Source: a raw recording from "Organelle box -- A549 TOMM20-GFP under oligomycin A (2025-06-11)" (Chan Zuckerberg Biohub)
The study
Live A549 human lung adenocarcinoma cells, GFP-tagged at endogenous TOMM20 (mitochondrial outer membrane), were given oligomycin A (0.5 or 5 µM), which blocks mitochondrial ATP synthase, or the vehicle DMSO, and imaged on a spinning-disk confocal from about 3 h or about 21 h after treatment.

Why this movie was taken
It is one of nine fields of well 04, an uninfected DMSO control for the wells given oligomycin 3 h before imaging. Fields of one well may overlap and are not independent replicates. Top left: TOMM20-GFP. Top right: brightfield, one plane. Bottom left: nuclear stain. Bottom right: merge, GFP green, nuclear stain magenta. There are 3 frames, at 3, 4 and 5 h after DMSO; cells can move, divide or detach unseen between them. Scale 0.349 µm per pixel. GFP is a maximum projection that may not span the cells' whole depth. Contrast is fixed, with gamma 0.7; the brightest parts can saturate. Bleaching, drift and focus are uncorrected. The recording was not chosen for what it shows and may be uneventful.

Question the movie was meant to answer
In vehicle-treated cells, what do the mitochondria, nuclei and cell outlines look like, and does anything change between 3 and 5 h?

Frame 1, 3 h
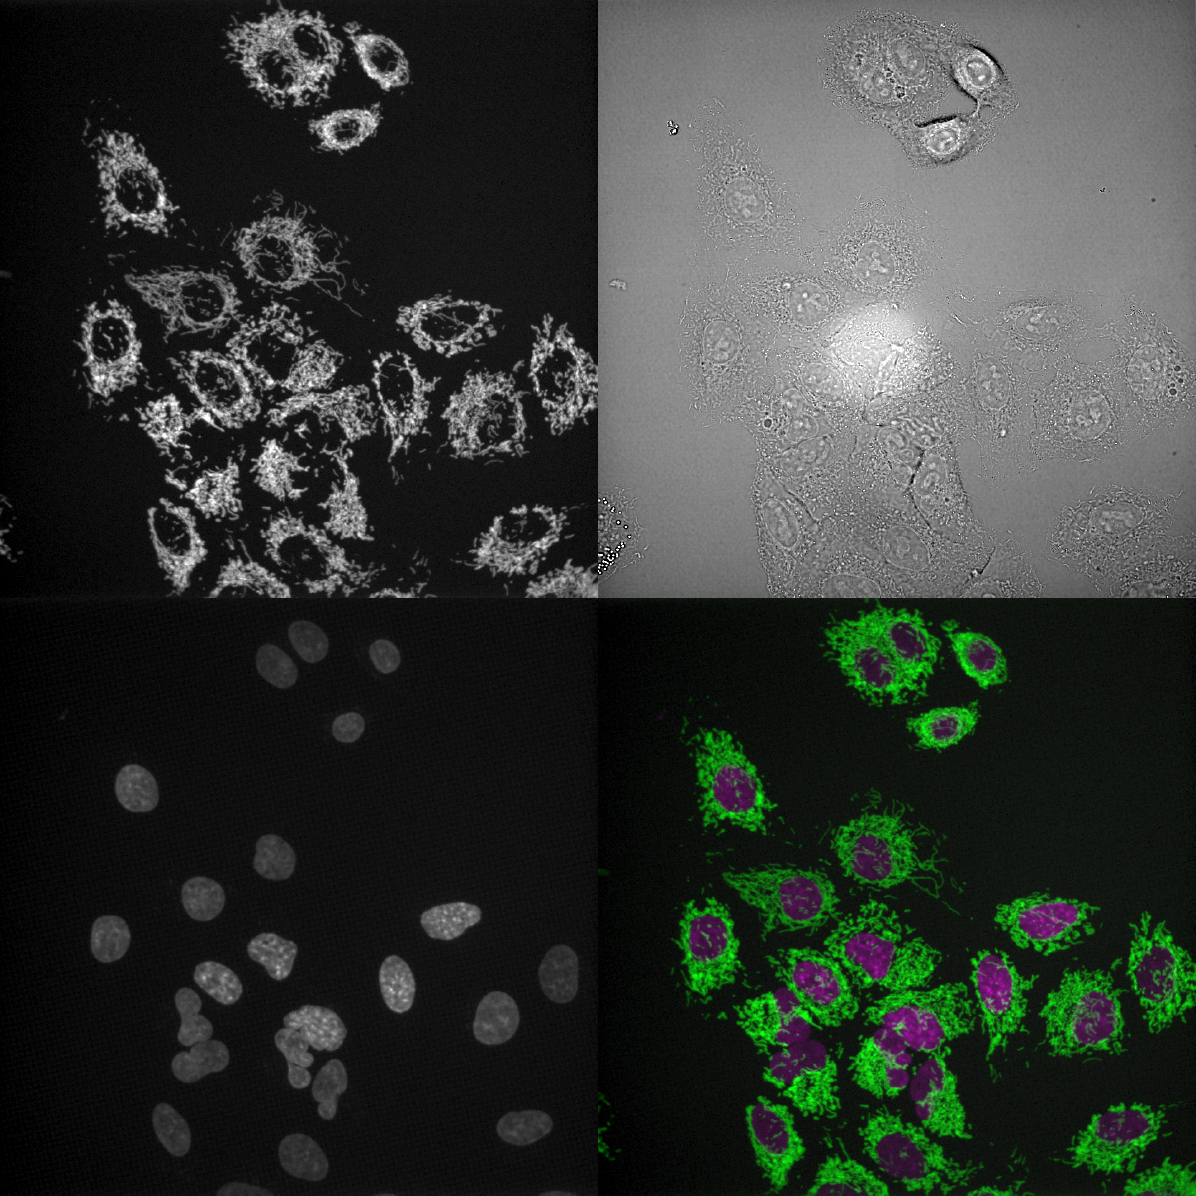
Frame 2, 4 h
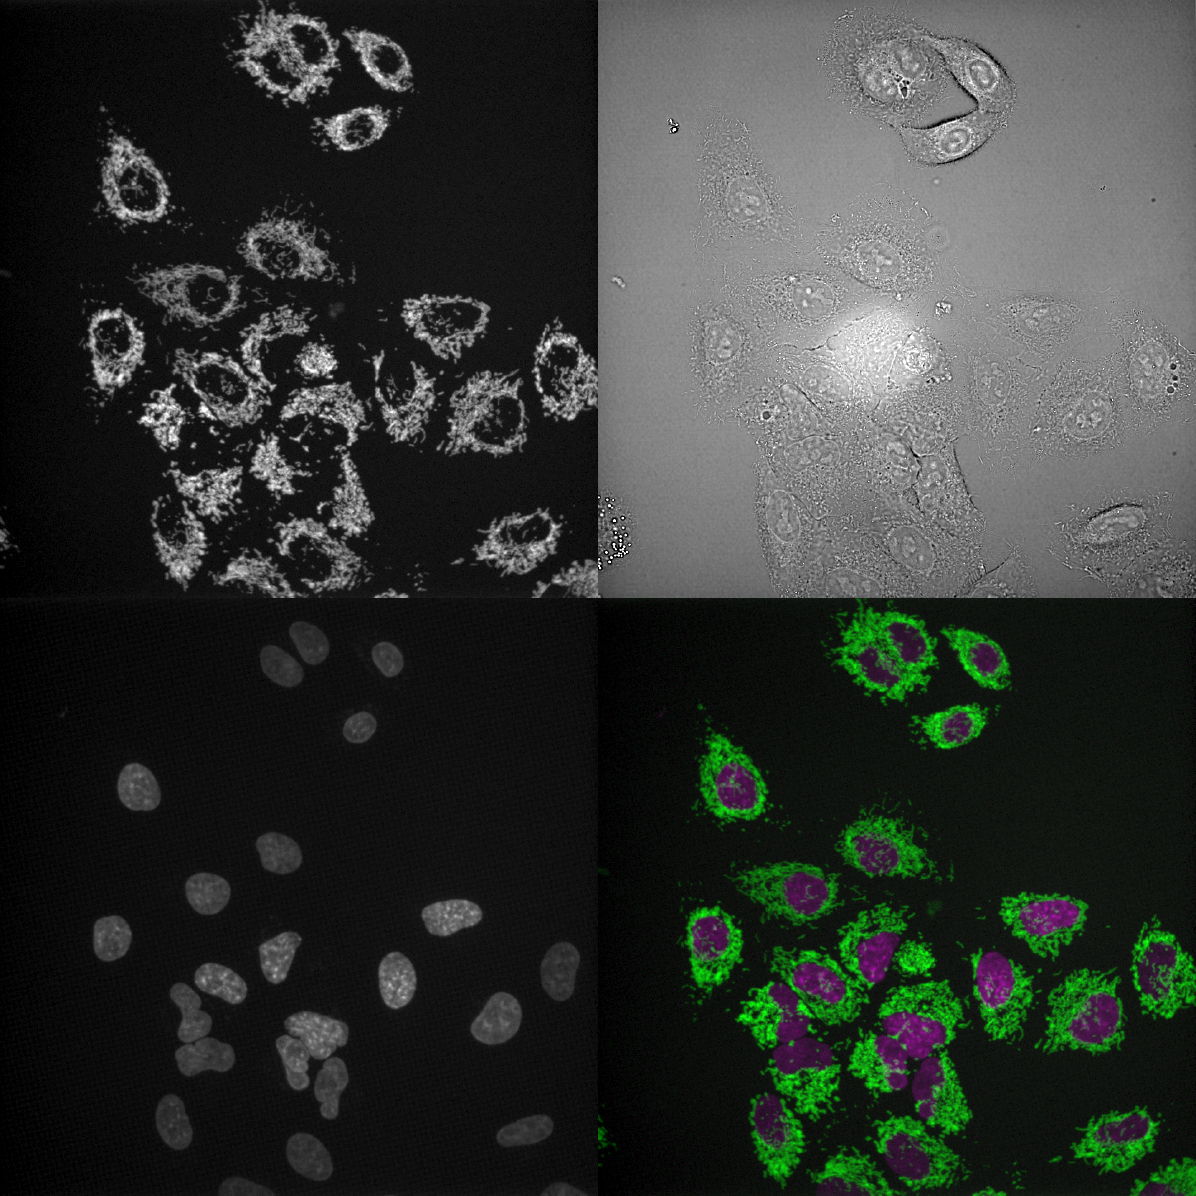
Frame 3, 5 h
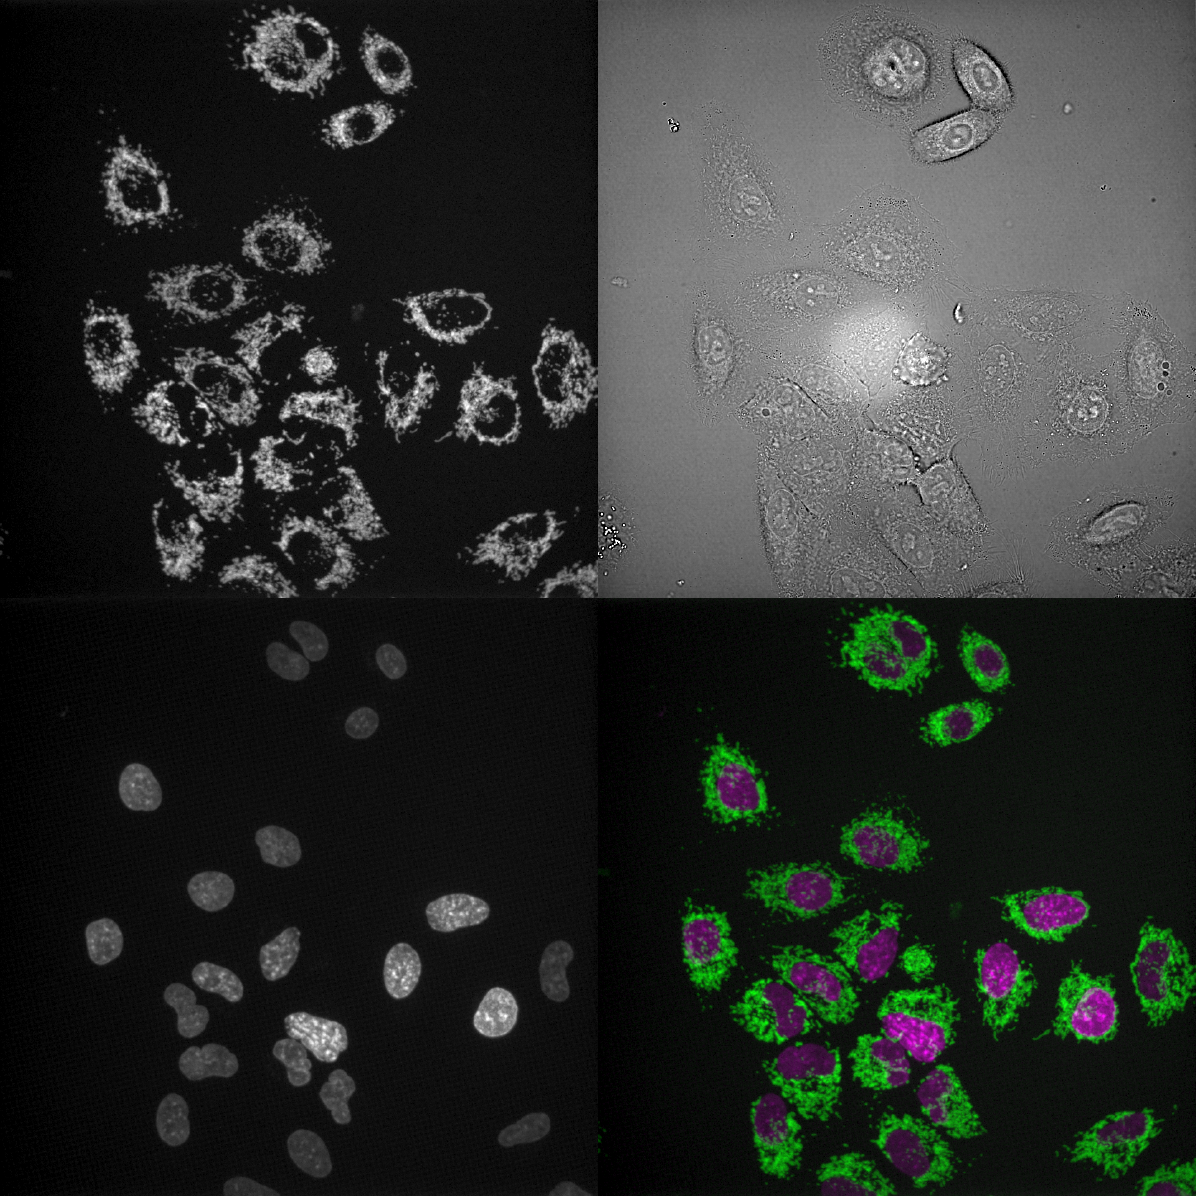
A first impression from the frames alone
Mitochondria withdraw toward the nucleus in vehicle cells while thin cell margins remain. Seen: the area covered by TOMM20-GFP falls in both hours by the earlier notes' estimate, and several cells keep a spread brightfield margin outside the contracted mitochondria. Known: dynein and kinesin balance sets mitochondrial position, and stress can shift it toward the nucleus. Inference: imaging light, dye or medium conditions may tilt that balance in cells with no oligomycin. This could mimic or mask a drug effect. Loss of thin edges from the imaged depth or a focus shift could contribute.

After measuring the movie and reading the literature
Mitochondria draw inward in vehicle cells during imaging
In lung cancer cells given only the drug solvent, the mitochondria seen in the recording drew in toward the nucleus within two hours in 17 of 20 tracked cells, while most cells kept some of their outer margin; the cause is untested, and loss of thin edges from the imaged depth is not ruled out.

What causes this cannot be tested here: there are no unilluminated or dye-free wells and no full-depth stacks. What follows is about the projected images.

Vehicle-treated A549 cells change between 3 and 5 h. At 3 h many have long mitochondrial tubules reaching into thin outer cytoplasm; by 5 h the network looks shorter or dotted and lies nearer the nucleus. In 17 of 20 tracked cells the radius holding 90% of the signal fell, median 8.0 to 6.2 µm. Signal more than 10 µm from the nucleus fell to 39%, against 75-79% near or over the nucleus. Dimming or blurring the first frame alters the radius by about 1%, so bleaching explains some area loss but not the redistribution. The first hour alone is not significant (11 of 20), and three cells do not show the shift.

Does the cell edge stay? Where mitochondria left, brightfield texture remained above cell-free background over at least 80% of the zone in 15 of 17 cells, against 6 of 14 in an oligomycin field where cells visibly round up. Close-ups agree for three cells and weakly for a fourth. Fibres or neighbours may contribute, texture weakens somewhat, and the pair at the top becomes compact.

Two more fields of the same well repeat the shift (21 of 23 and 24 of 34 cells). A well first imaged 21 h after DMSO starts similarly spread and declines in 13 of 20, not significant. That weakly favours time on the microscope over DMSO age. In that field signal over the nucleus falls more than far-out signal, a result against simple withdrawal and compatible with a changed imaging depth. Oligomycin fields shift further (r90 0.68 and 0.57), so this drift could inflate but would not mimic the whole drug response. Fields of a well may overlap and cells in one field are not independent.

Mild imaging-session stress is the best explanation at about 55%; loss of thin edges from the projected depth is the strongest rival at about 30%. Nuclear stain rises, but tracks withdrawal in one vehicle field of four, so a dye cause is not supported. Motors are untested.

The record has no paper and does not mention this. Stress-driven fragmentation and perinuclear clustering are well known, including after oligomycin, and light can reshape mitochondria. What remains is a measured drift in vehicle cells: a control warning. The deciding test is full-depth stacks of wells first lit at 5 h, with and without dye.

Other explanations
1. The maximum projection loses thin peripheral or basal mitochondria as focus shifts or cells thicken: about 30% as main cause. For: the depth span is unknown; several cells look taller at 5 h; signal over the nucleus also falls (0.76 in main) and in the 21 h vehicle field falls more (0.55) than signal >10 µm out (0.70), which is not what simple withdrawal predicts. Against: in main the nucleus/inner-ring ratio falls in only 9/20 cells while the >10 µm zone falls to 0.39; one fixed debris item keeps brightfield sharpness (25.9, 25.9, 26.5), though a second varies (9.3, 10.8, 7.5) and may itself move; GFP fine contrast falls only 0.162 to 0.149.
2. Bleaching or thresholding: part of the area loss; simulated dimming changes r90 by 1%. Under 5% as whole cause of the redistribution.
3. Whole-cell retraction: contributes in some cells (top pair; 2 of 17 cells below the margin criterion). About 10% as main cause.
4. DMSO exposure time: disfavoured, not excluded, by one 21 h field.

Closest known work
Nearest opened: PMC13419819 (passages): FCCP, MitoBloCK-6 and oligomycin cause fragmentation and perinuclear clustering (U2OS, 3T3-L1), and it calls stress-induced clustering well known. Same: inward move with fragmentation. Differs: drug-induced against DMSO. Left as new: only the size of a drift in vehicle A549 cells over a three-frame recording.
PMC11853634 (passages): fluorescent light exposure changes mitochondrial shape in dyed fibroblasts, differing between microscopes. Differs: pearl-necklace form, red dyes; no perinuclear withdrawal in the passages read.
PMC12302250 (passages): bafilomycin causes retrograde relocation in T24 cells. Differs: drug.
PMC11468280 (passages): Hoechst dose and light in live imaging, scored by proliferation and signalling; no mitochondrial position in the passages read.
PMC10691360 (abstract only): chlorin-e6 photo-oxidation shortens mitochondria in 60-80 s.
PMC6277708 (abstract only): mitochondrial fission in blue-light damage of R28 cells.

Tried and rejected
Automatic brightfield footprints: first outlined background; second stayed flat even in the rounding drug field; replaced by the vacated-zone texture test, which detects that rounding. A lenient 30% texture cut-off passed every cell, rounded ones included, so the 80% cut-off is used; it was chosen after seeing the values. Field overlap as a natural double-light test: no consistent match. Distance from field centre and dye load: inconsistent. Fragment length falls but is biased by dimming.

